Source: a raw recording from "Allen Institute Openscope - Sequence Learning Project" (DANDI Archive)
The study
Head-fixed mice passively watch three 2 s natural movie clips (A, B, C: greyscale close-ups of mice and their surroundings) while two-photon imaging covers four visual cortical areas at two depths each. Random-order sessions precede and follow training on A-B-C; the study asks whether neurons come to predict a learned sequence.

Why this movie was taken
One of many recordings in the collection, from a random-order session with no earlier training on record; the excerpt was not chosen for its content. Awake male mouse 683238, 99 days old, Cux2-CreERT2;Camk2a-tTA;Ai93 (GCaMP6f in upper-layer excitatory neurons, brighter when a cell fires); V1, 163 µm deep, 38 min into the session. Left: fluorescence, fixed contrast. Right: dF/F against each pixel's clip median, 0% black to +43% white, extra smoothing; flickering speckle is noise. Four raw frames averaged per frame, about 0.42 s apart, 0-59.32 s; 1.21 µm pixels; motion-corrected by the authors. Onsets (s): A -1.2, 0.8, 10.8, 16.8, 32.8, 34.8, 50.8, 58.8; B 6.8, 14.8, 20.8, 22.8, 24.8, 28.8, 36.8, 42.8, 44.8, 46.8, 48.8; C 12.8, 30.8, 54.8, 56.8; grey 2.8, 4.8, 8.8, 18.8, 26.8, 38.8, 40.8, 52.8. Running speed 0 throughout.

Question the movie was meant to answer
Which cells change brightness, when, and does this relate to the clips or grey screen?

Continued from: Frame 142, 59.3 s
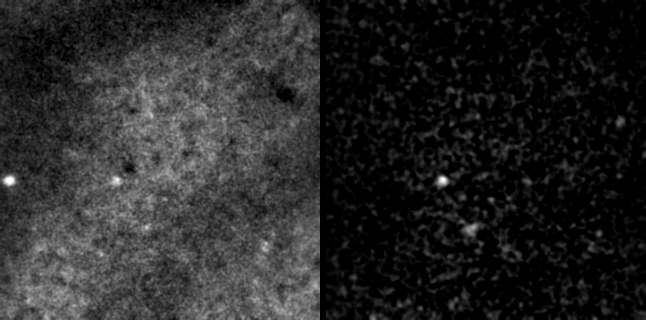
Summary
Layer 2/3 excitatory neurons in V1 fire sparsely, in brief bursts. Spikes admit calcium, GCaMP6f brightens, and the signal fades as calcium is cleared and the sensor decays. While the mouse stayed still, firing passed among small groups of cells, and each clip had its own. In clip B an edge pair led at about 0.5-1 s, and a central neuron fired strongly from about 1 s until near the clip's end (8.0-8.4, 16.0-16.4, 22.3, 24.0-24.4, 26.1-26.5, 30.3, 38.3, 44.2 and 50.1-50.5 s). It shut down whether B, grey, C or A followed. In clip C a lower-central cell fired at about 0.8 s, then a lower-left and an upper-left one at about 1.2 s. In clip A a neuron beside the upper vessel gap fired, with variable strength and onset. Grey screen also brought strong bursts, at 10.5, 20.2-20.6, 27.8-28.2 and around 42 s, so internal drive or offset responses contribute. Neuropil followed the stimulus too: it started B about 1% below its median, averaged 2% above at 0.8-1.6 s and fell by the end, and it stayed about 1.3% low for the first 1.2 s of grey before recovering. A deeper V1 plane of the same mouse shows the same course. In other work, neuropil in this layer responds to visual stimuli more reliably than single cells [PMC5519560].

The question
Yes, for a few cells. The edge pair responded in all eleven Bs, with variable amplitude. The central neuron was strong in nine, at about a quarter of its usual signal in the one at 46.8 s and barely above noise in the one at 44.8 s. A small cell beside the lower of the pair also preferred late B. The three C cells responded in all four Cs. The vessel-gap cell responded in all seven As sampled beyond 0.5 s: strongly in four, at under half strength at 18.1 s and faintly at 33.2-33.7 and 36.2 s; the last A is cut off too early to count. Shuffling the order of the clips did not reproduce these preferences, and they survived a screen of 49 active sites. No cell passed that screen for grey, although two fired strongly in more than one grey. Each cell reappeared within about a micrometre of the same place. This excerpt cannot test learned prediction.

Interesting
The central neuron's burst almost disappeared in the Bs at 44.8 and 46.8 s, then recovered in the fourth consecutive B. Simple adaptation is unlikely, because it recovered without a pause and earlier consecutive Bs caused no fatigue. The edge pair was near its usual strength in the first weak B and weak in the second, so the whole ensemble did not fail together. A change in gaze, arousal or gain is likelier; confidence is moderate. Trial-by-trial traces with pupil size and eye position would test it.

Two neighbours beside the left vessel gap lit up together late in grey at 20.6 s and again around 42 s, one slightly before the other the second time; one of them also fired late in grey at 6.7 s. They could share input or be connected, but this repeat did not survive the screen, so confidence is low. Pairwise correlations over the whole session, with neuropil subtracted, would test shared activity; paired recordings would test connection.

One cell at the left edge stayed bright with no clear dF/F change throughout. It may be overexpressing sensor, have a filled nucleus, or be unhealthy. I am confident of its steadiness, not its cause. Higher-resolution imaging for nuclear filling, or targeted recording, would decide.

